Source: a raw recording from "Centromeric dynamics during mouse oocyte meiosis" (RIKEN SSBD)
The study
Confocal time-lapses of mouse oocytes in meiosis, on SUMO, PIAS ligases, Sgo2 and PP2A at centromeres, and on centromeric cohesion.

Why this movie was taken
It is one of several recordings of oocytes expressing mNeonGreen-CENP-C, made in Sgo2-/- and Sgo2+/+ genotypes, so presumably for comparison. This oocyte is Sgo2-/-. Left panel: fluorescence, a maximum projection of 21 planes 1.2 µm apart, so depth is lost and signals at different heights can overlap. Green is mNeonGreen-CENP-C, which targets kinetochores; magenta is not named for this set and is probably H2B-mCherry (chromosomes). Right panel: transmitted light, middle plane only. Each panel is a field of about 30 µm (0.068 µm per pixel). There are 398 frames, about 1.81 min apart, from 0 to 716.7 min; the meiotic stage at the first frame is not recorded, and no treatment is mentioned. Two frames are missing and black. Jumps of the whole field are probably microscope re-centring. Images are smoothed, gamma 0.8, with fixed contrast per channel; bleaching is uncorrected. The recording was not chosen for what it shows and may be uneventful.

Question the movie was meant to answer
In an oocyte lacking Sgo2, how are the CENP-C signals and the chromosomes arranged, and how, if at all, does this change over the recording?

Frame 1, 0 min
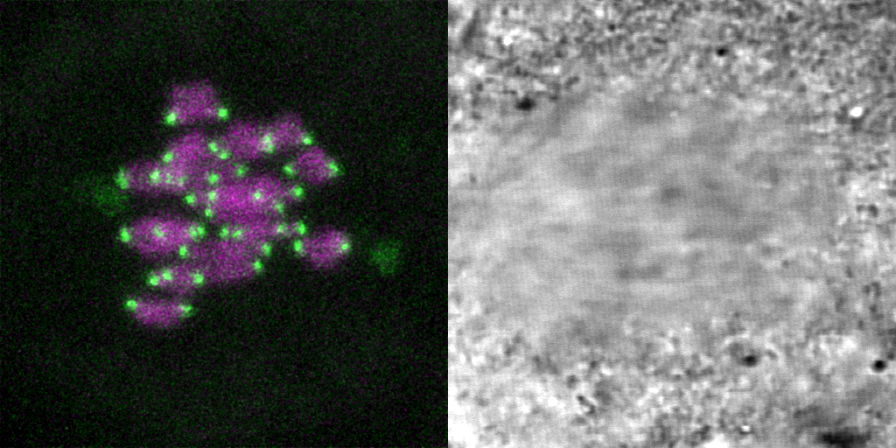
The system is the chromosome set of a mouse oocyte in meiosis. Normally, 20 bivalents, each a pair of homologues linked by chiasmata and by cohesion along the arms, attach to a spindle. The two sister kinetochores of each homologue act as one unit, so homologues are pulled to opposite poles. At anaphase I separase cuts the meiotic cohesin subunit Rec8 on the arms, while Sgo2 recruits PP2A to keep centromeric Rec8 dephosphorylated and uncut, holding sisters together until meiosis II. In other studies, oocytes without Sgo2 segregate homologues but then lose sister cohesion too early. The film can show whether CENP-C-marked sister kinetochores stay paired here.

This oocyte is in meiosis I, probably prometaphase. Many chromatin bodies are bivalents carrying CENP-C at opposite ends, mostly lying along one shared axis, as expected if homologous kinetochores are pulled toward opposite poles. The bivalents are still spread along that axis instead of forming a tight plate, so congression seems incomplete. Some CENP-C foci look double, perhaps resolved sisters, though the projection can also overlap neighbours. A granule-free zone in transmitted light is probably the spindle region, and two faint CENP-C-channel patches flanking the chromosomes may mark its poles.

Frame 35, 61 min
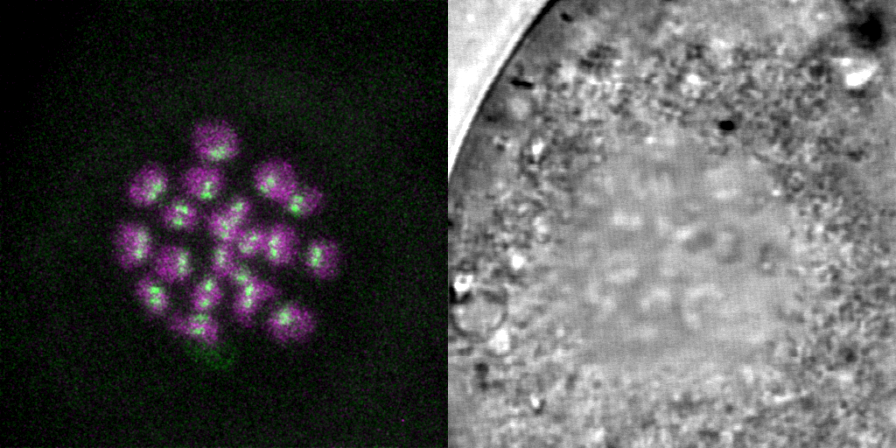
The bivalents stay intact and turn together, most likely because the spindle, or the whole oocyte, tips until its axis points nearly along the line of view. The bivalents hold roughly the same direction for the first half hour, then swing as a set by 51 min. By 61 min most appear as compact bodies with their CENP-C foci crowded near the middle, and the remaining faint patch, the probable pole, has shifted around the chromosomes to lie close beside them. Such uniform shortening suits foreshortening better than 20 simultaneous losses of tension, and no homologue separation is visible. The cell edge entering view could reflect rolling or re-centring.

Seen nearly end-on, the chromosomes form a well-spaced disc, as a plate viewed from a pole would. The spread I earlier read as incomplete congression may therefore have been partly an oblique view. The close foci probably include homologous kinetochores overlapping in projection, so they do not report sister separation.

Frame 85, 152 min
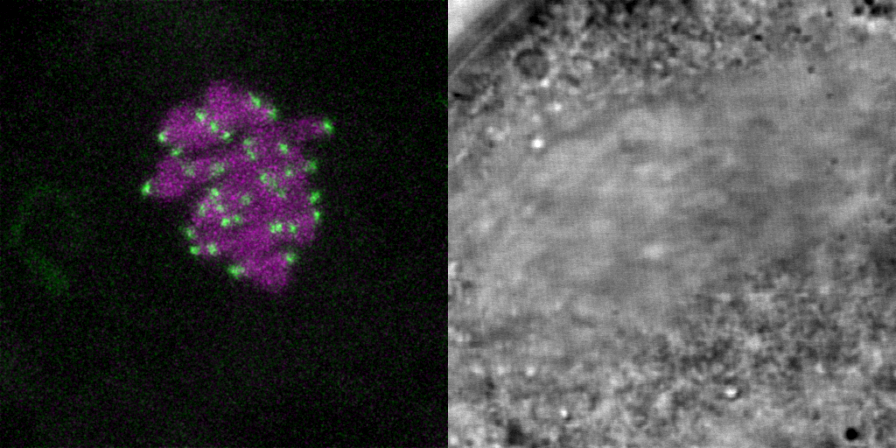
The spindle turns back toward side view and the oocyte stays in meiosis I, with its bivalents intact. By 76 min CENP-C foci again lie at opposite ends of many bivalents, which supports foreshortening rather than lost tension as the reason they crowded together at 61 min. The probable poles move away from the chromosomes. At 107 and 121 min faint patches flank them roughly 25 µm apart, a plausible meiosis I spindle length, and the granule-free zone is now elongated and streaked along the same axis, as expected of aligned microtubules.

The bivalents form one crowded group between these poles, though overlap in a still-tilted view may account for some of the crowding. At 152 min single bivalent ends, each tipped with CENP-C, protrude on both poleward sides, probably kinetochores under pull. No two chromosome sets have parted, so chiasmata and arm cohesion probably still hold the homologues together. Some foci look double, but overlap prevents judging whether sister kinetochores have separated.

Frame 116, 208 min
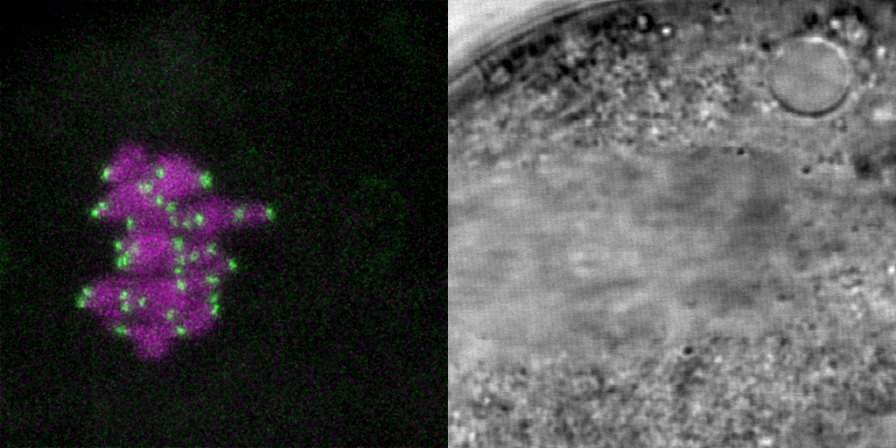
The bivalents settle into a metaphase I-like arrangement while homologues stay joined. As the spindle axis swings a little further into the viewing plane, the bivalents line up in parallel, and by 181-190 min they form a band about 15 µm long across the spindle. CENP-C foci fringe both poleward faces, as expected of homologous kinetochores pulled in opposite directions. Faint CENP-C-channel patches beyond both faces at 161-181 min still fit spindle poles, so some of the crowding at 152 min was probably tilt.

Alignment is not perfect or static. One CENP-C-tipped arm reaches poleward at 152-161 min, is less exposed at 170-181 min, and a thin arm again protrudes from 190 min, reaching about 3 µm past its neighbours at 208 min. This may be one bivalent stretching or shifting under uneven pull, though its identity cannot be followed through the projection. A single arm is not anaphase. Close double foci probably include sister kinetochores still side by side, with no sign of sisters dispersing.

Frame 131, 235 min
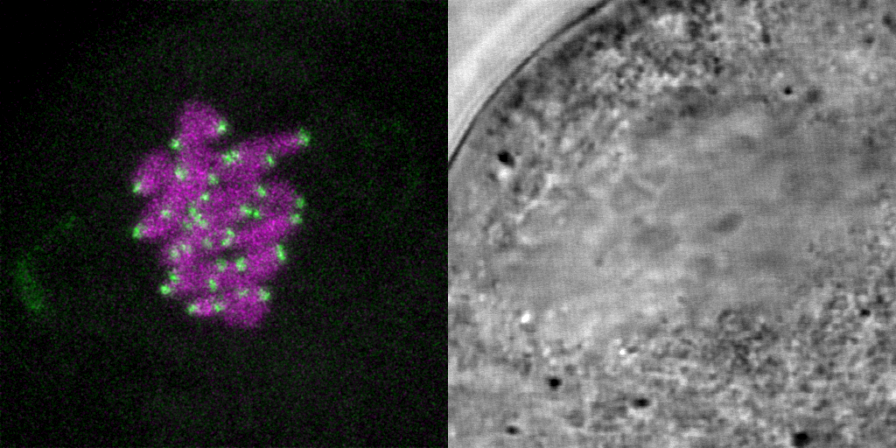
The oocyte stays in metaphase I with homologues still joined, while the whole spindle swings by roughly 20°. Bivalents and the granule-free streaks tilt together, and by 231-235 min many bivalents show as parallel rods tipped with CENP-C. Faint patches, the probable poles, remain on both sides, the nearer one sharpening into a bar at 235 min.

One CENP-C-tipped arm points toward the same pole in every view here. It is therefore probably a single bivalent, held off the plate or stretched by uneven pull, not a passing fluctuation. It still leads its neighbours by about 2 µm, without clear poleward progress. Many foci lie within the chromosome mass, so either the view is still oblique or some bivalents are unevenly placed.

About 36 to 38 foci can be distinguished, close to the 40 expected if each of 20 bivalents carries two pairs of sister kinetochores and a few overlap. Some look double but stay close, so no wide sister separation is evident. That is expected if loss of Sgo2 matters for cohesion mainly once separase acts.

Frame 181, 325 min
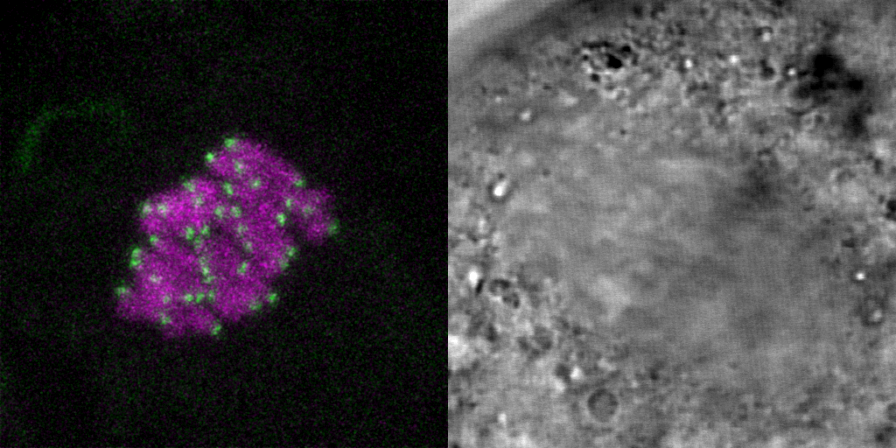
The oocyte stays in metaphase I for another 90 min while its spindle turns through roughly 60°. The bivalents, the granule-free zone's streaks and the CENP-C-channel patch taken as a pole swing together, mostly gradually. The spindle axis goes from roughly parallel with the nearest visible cell edge to pointing more toward it. Spindles in other mouse oocytes reorient before moving to the cortex. Here the chromosomes come no closer: their centre, about 15 µm from this edge until 251 min, appears roughly 17-20 µm from it where the edge can be judged up to 325 min. The edge also blurs, so cell rolling or a change of imaged plane could explain much of that widening.

From 265 to 311 min the bivalents lie in parallel rows with CENP-C foci fringing both poleward faces, so homologues are still joined under opposing pull. The arm that led its neighbours no longer stands clear from 249 min. Uneven pull that later balanced fits better than a bivalent permanently off the plate, though tilt could contribute.

The patch opens from a bar into an arc by 260 min, as a broad, ring-like acentriolar pole might when seen obliquely. Double foci remain close, showing no obvious sister dispersal.

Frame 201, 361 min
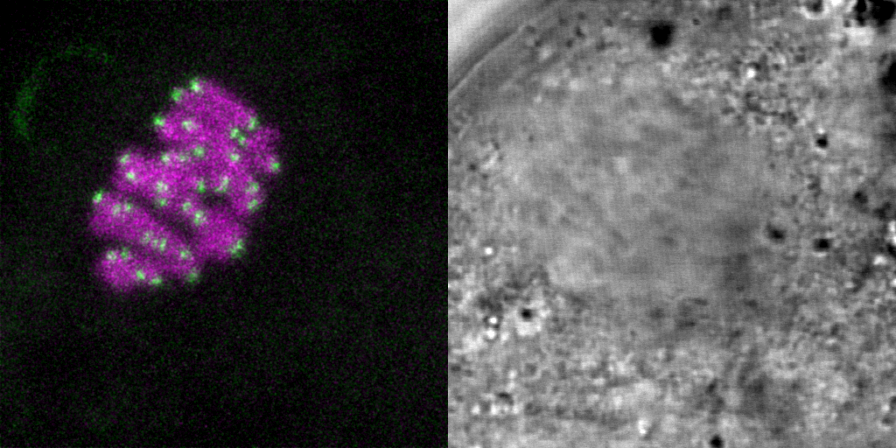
The spindle appears to move back toward the cortex with its chromosomes still in metaphase I. The centre of the bivalent set goes from roughly 17 to 20 µm from the nearest cell edge at 325-338 min to about 15 µm at 361 min, most clearly after 348 min. By then the arc-shaped pole patch lies only a few micrometres from that edge, and the granule-free zone reaches nearer to it too. In other mouse oocytes, actin drives such movement, setting up a small polar body. Because the gap itself narrows, re-centring alone cannot explain this. However, it only restores the gap of about 15 µm seen at 235-251 min, so rolling or a shift of the imaged plane may account for much of it, and net migration is not established.

The plate lies roughly parallel to the cell edge, so the spindle points one pole at it. At 338-348 min, clear gaps between rows show bivalents as rods with CENP-C at both ends, meaning homologues remain joined. Close double foci, probably sister kinetochores, stay together within the limits of the projection. So far, the oocyte without Sgo2 keeps its bivalents intact, as expected before separase acts.

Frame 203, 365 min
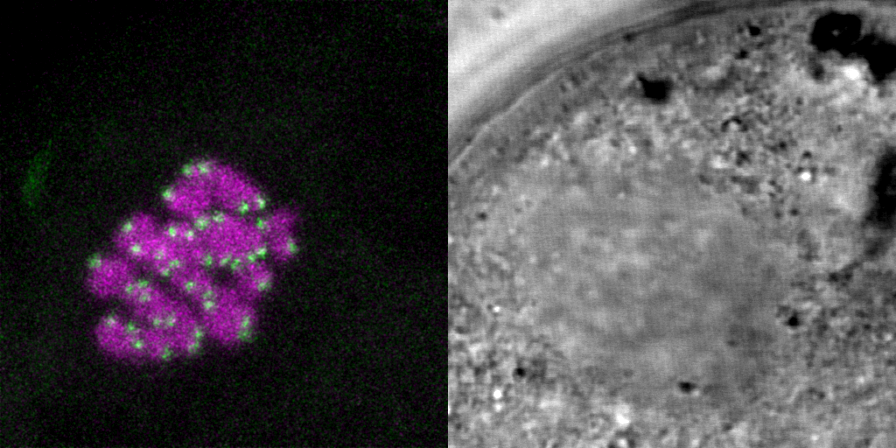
The chromosomes loosen slightly over these four minutes, but the homologues have not clearly parted. The gaps between neighbouring bivalents widen, most visibly around the one at the end of the plate, and the group spreads about 1 µm along the spindle axis. CENP-C foci still mark both ends of several rods, and no chromatin-free midzone has opened. The change may be the first slackening of chiasmata as arm cohesion is cut, or just the plate tilting. The probable pole's shift from an arc to a compact patch in the same interval favours tilt as at least part of the cause.

The cortical approach does not continue. Most of the displacement is shared by the cell edge, so it is re-centring, and the chromosomes end no nearer the edge, perhaps 1 µm deeper. Close double foci stay together, so without Sgo2 sister kinetochores still show no clear dispersal.

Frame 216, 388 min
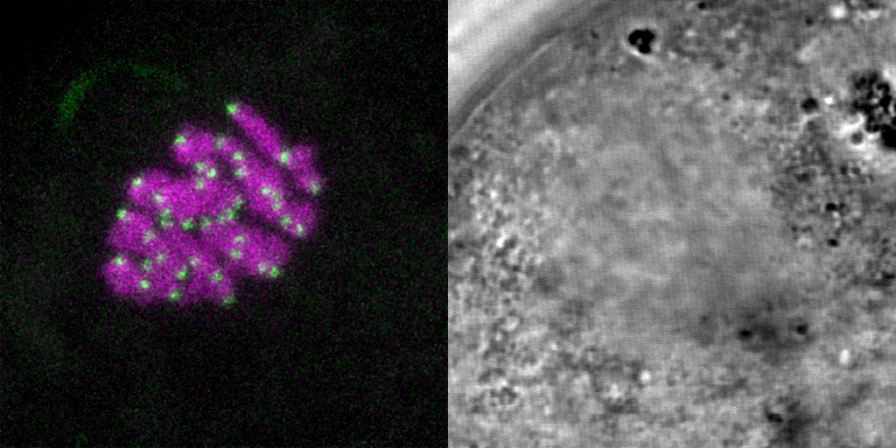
The oocyte remains in metaphase I, and the loosening at 365 min does not lead into anaphase. Most gaps tighten again, no chromatin-free midzone opens, and the bivalents settle into parallel rows pointing along the spindle axis, with CENP-C foci on both poleward faces. Tilt or a brief rearrangement now explains that loosening better than arm cohesion being cut.

At one end of the plate, a slender bivalent comes to stand clear. Its two terminal CENP-C foci stay about 4 µm apart until 385 min, then lie nearly 5 µm apart at 388 min, as its leading tip juts toward the cortical pole. Stronger pull on its kinetochores could stretch it, but rotation into the viewing plane would look similar, and chromatin still joins both ends.

The probable pole stays about 2 µm from the cell edge and the plate comes little closer, so the cortical approach has largely paused. Close double foci, probably sister kinetochores, show no dispersal without Sgo2.

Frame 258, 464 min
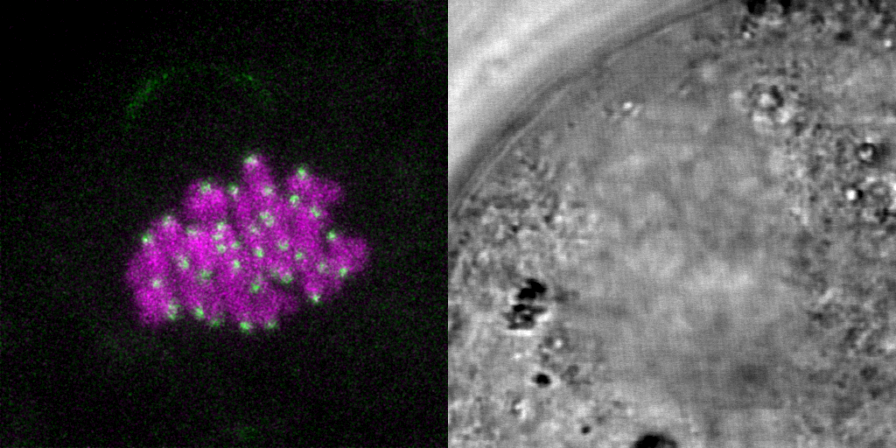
The oocyte stays in metaphase I, homologues still joined, while its spindle swings by roughly 25°. The bivalents and the arc-shaped probable pole turn together, with most of the bivalents' turn after 413 min. An axis that pointed almost straight at the cell edge now meets it obliquely. The edge keeps its orientation, so this is spindle movement within the cell or rolling, not re-centring. The cortical approach remains stalled, with the pole within a few micrometres of the edge and the plate no nearer.

The slender bivalent's terminal foci return to about 4 µm apart by 401 min, so its lengthening at 388 min was not the start of separation. From about 421 min its CENP-C-tipped end is the foremost on the cortical face, leading neighbours by 1 to 2 µm around 450-459 min, and by 464 min its lead has shrunk to about 1 µm. Its kinetochore may be pulled harder than its neighbours', though tilt could contribute. The gaps between bivalents narrow by 464 min, probably through tilt. CENP-C foci still fringe both poleward faces, and a faint opposite patch gives a plausible spindle length near 25 µm.

No midzone opens and close double foci do not disperse. Separase has probably not yet acted, so Sgo2's protection of centromeric cohesion remains untested.

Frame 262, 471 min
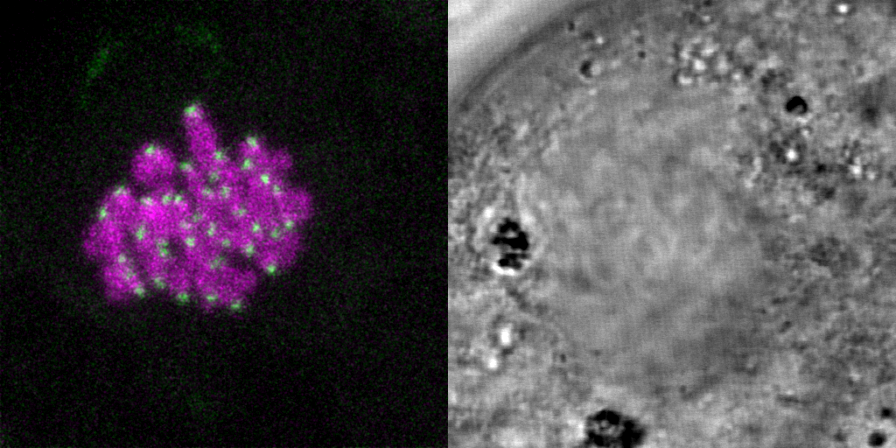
The oocyte remains in metaphase I, but one CENP-C-tipped chromosome arm shifts quickly toward the cortical pole. Between 464 and 466 min its tip goes from about 1 to 2 µm ahead of its nearest neighbour, then holds roughly that lead to 471 min. It is the end of the slender bivalent seen since about 377 min, whose tip can be followed from frame to frame and already led this face before 464 min. The advance is therefore the regaining of a lead, not a new departure. Its nearest neighbours do not advance with it at first, so whole-spindle tilt alone is a poor explanation. More likely the kinetochore at its tip is again pulled harder, stretching or displacing a single bivalent. Chromatin still joins the arm to the mass.

Gaps around some bivalents also widen slightly, as they did reversibly at 365 min, so this is not yet evidence of arm-cohesion loss. No midzone opens, and CENP-C foci still fringe both poleward faces. Close double foci, probably sister kinetochores, show no clear dispersal. Chromosomes, probable pole and cell edge shift together, so the field was re-centred and the cortical approach has not clearly resumed.

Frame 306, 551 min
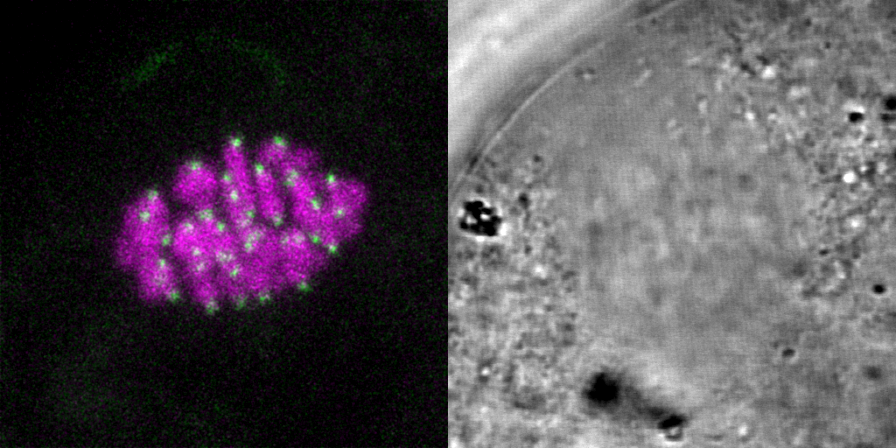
The oocyte stays in metaphase I for another 80 min, with homologues still joined and the spindle continuing to rearrange its bivalents. By 551 min the plate is about 1 to 2 µm broader and several bivalents show as parallel rods. One slender rod has CENP-C at both ends, nearly 4 µm apart. Gaps between rods and rows come and go, but no midzone opens, so tilt is a likelier cause than arm-cohesion loss.

The arm leading toward the cortical pole loses and regains ground more than once. It leads its nearest neighbour by about 2 µm until 484 min, falls nearly level between 491 and 505 min, leads by about 1 µm at 511 min, is almost level again at 518-531 min, leads by a little over 1 µm at 538 min and is level at 543-551 min. If it is one bivalent, as its constant neighbours suggest, its kinetochores are probably still attached and pulled with fluctuating force, rather than released.

The probable pole, now a more continuous arc, stays within a few micrometres of the cortex, so the approach remains stalled. Close double foci show no dispersal, leaving Sgo2's protection of centromeric cohesion untested.

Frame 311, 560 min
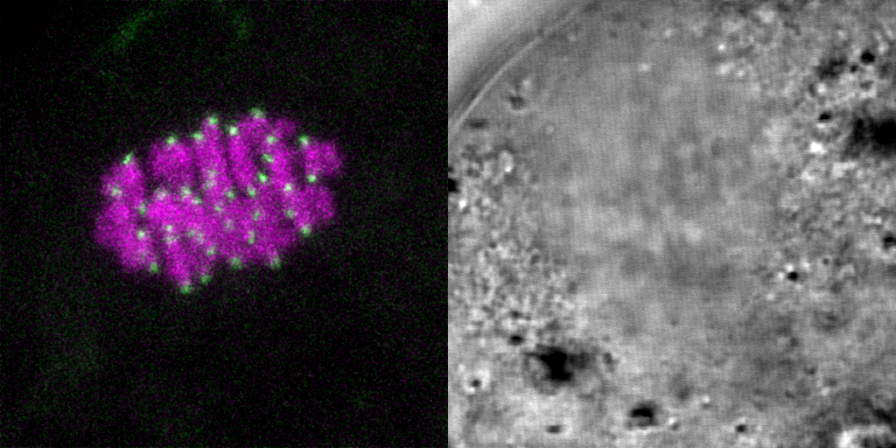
The oocyte stays in metaphase I, with opposing pull on its kinetochores still held in check by the links between homologues. The slender bivalent seen at 551 min keeps CENP-C at both ends. These foci remain just under 4 µm apart until about 554 min, then lie about 4.3 to 4.5 µm apart by 558-560 min. Stretching is possible, but slight rotation into the viewing plane would do the same, and a similar lengthening at 388 min reversed. Chromatin still spans the rod.

The arm that led toward the cortical pole remains level with its neighbours, so its pull is probably balanced for now. The probable pole keeps its distance from the plate and cortex, and shared displacement reflects re-centring. No midzone opens. Two foci beside the slender rod lie over 1 µm apart, but the projection cannot show whether they are sisters. Nothing in this interval can yet be tied to the loss of Sgo2.

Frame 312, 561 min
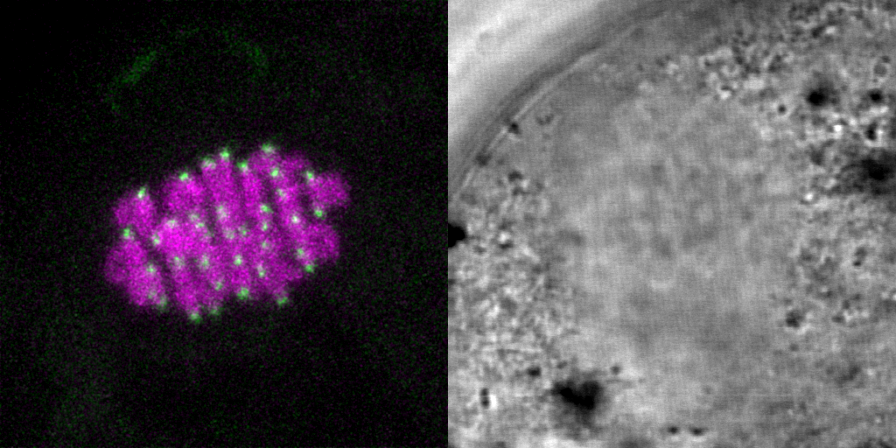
The oocyte stays in metaphase I, with its bivalents still joined and pulled from both sides. Over this one interval the gaps between several rods become clearer, but they run along the spindle axis, between neighbouring bivalents. Homologues parting would instead open a gap across that axis, separating the two rows of kinetochores, and the distance between the CENP-C-fringed poleward faces does not grow. A slight turn or repacking of the plate is the simplest explanation.

The slender bivalent's terminal foci remain about 4.3 µm apart, so its recent lengthening holds without progressing. At the plate's end, a shorter bivalent's likely pair of foci goes from about 2.2 to 3 µm apart, still joined by chromatin, which could be stretch or tilt. The two foci beside the slender rod keep their roughly 1.2 µm spacing, so they are not moving apart.

Plate, probable pole and cell edge shift together, which is re-centring. Nothing in this interval can yet be tied to the loss of Sgo2.

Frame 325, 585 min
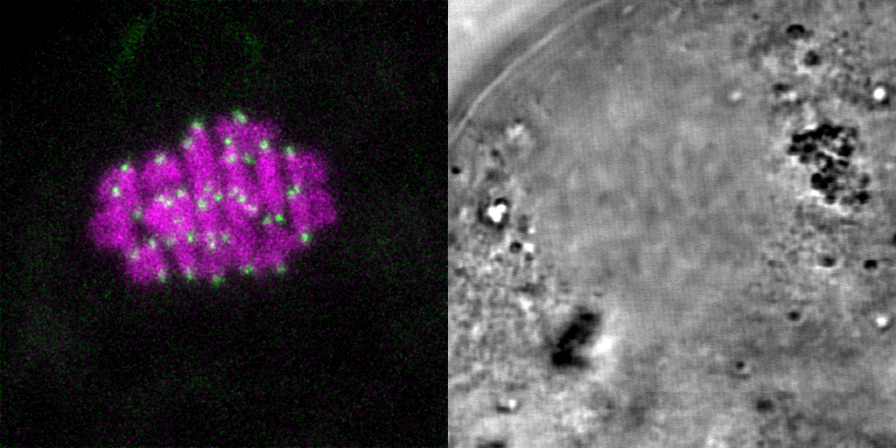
The oocyte stays in metaphase I, and unequal pull probably continues to move individual bivalents while homologues remain linked. One CENP-C-tipped arm goes from nearly level with its neighbours to leading them by about 1.7 µm toward the cortical pole at 569 min, then loses most of that lead by 585 min. It is the neighbour of the arm that gained and lost ground up to 551 min, which stays level here, so at least two bivalents show such excursions. This suggests that their kinetochores stay attached and that chiasmata resist the pull, though slight tilt could contribute.

Near the plate's end, a slender rod stands clear at 581-585 min with CENP-C at each end, about 5 µm apart. I cannot trace it reliably to the slender bivalent noted before. Its far end carries two foci about 1 µm or less apart, lying across the spindle axis, as sister kinetochores side by side might, but they could belong to neighbours. They do not spread.

The poleward faces stay about 10 µm apart and no midzone opens, so arm cohesion probably still holds. Plate, probable pole and cell edge shift together by re-centring, so cortical approach remains stalled and Sgo2's protection of centromeric cohesion untested.

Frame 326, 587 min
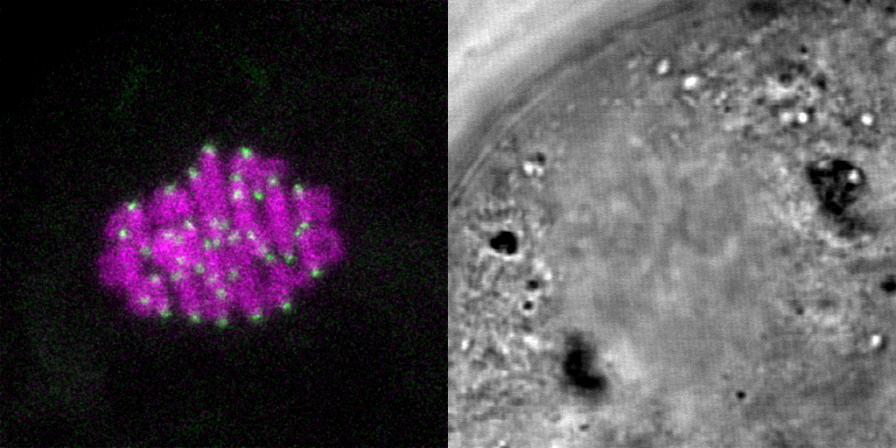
The oocyte stays in metaphase I with its bivalents still joined, although the set lengthens slightly along the spindle axis. The outermost CENP-C foci on the two poleward faces go from about 11 to 11.7 µm apart. The arm that repeatedly led the cortical face up to 551 min, and lay level while its neighbour led at 569 min, now moves about 0.5 to 0.8 µm ahead again. Stronger pull or early slackening of chiasmata could produce this. A small tilt could too, and similar loosening reversed before. No chromatin-free midzone opens.

Near the plate's end, the slender rod keeps CENP-C at both ends, now a little over 5 µm apart. The two foci at its far end move from about 0.8 to nearly 1.4 µm apart, across the spindle axis. This weakens my earlier suggestion that they were sister kinetochores: one now lies closer to a neighbouring rod's foci, so they probably belong to different bivalents. Early sister separation without Sgo2 remains possible but cannot be inferred from a projection.

Chromosomes, probable pole and cell edge shift together, mainly by re-centring, so renewed cortical approach is not evident.

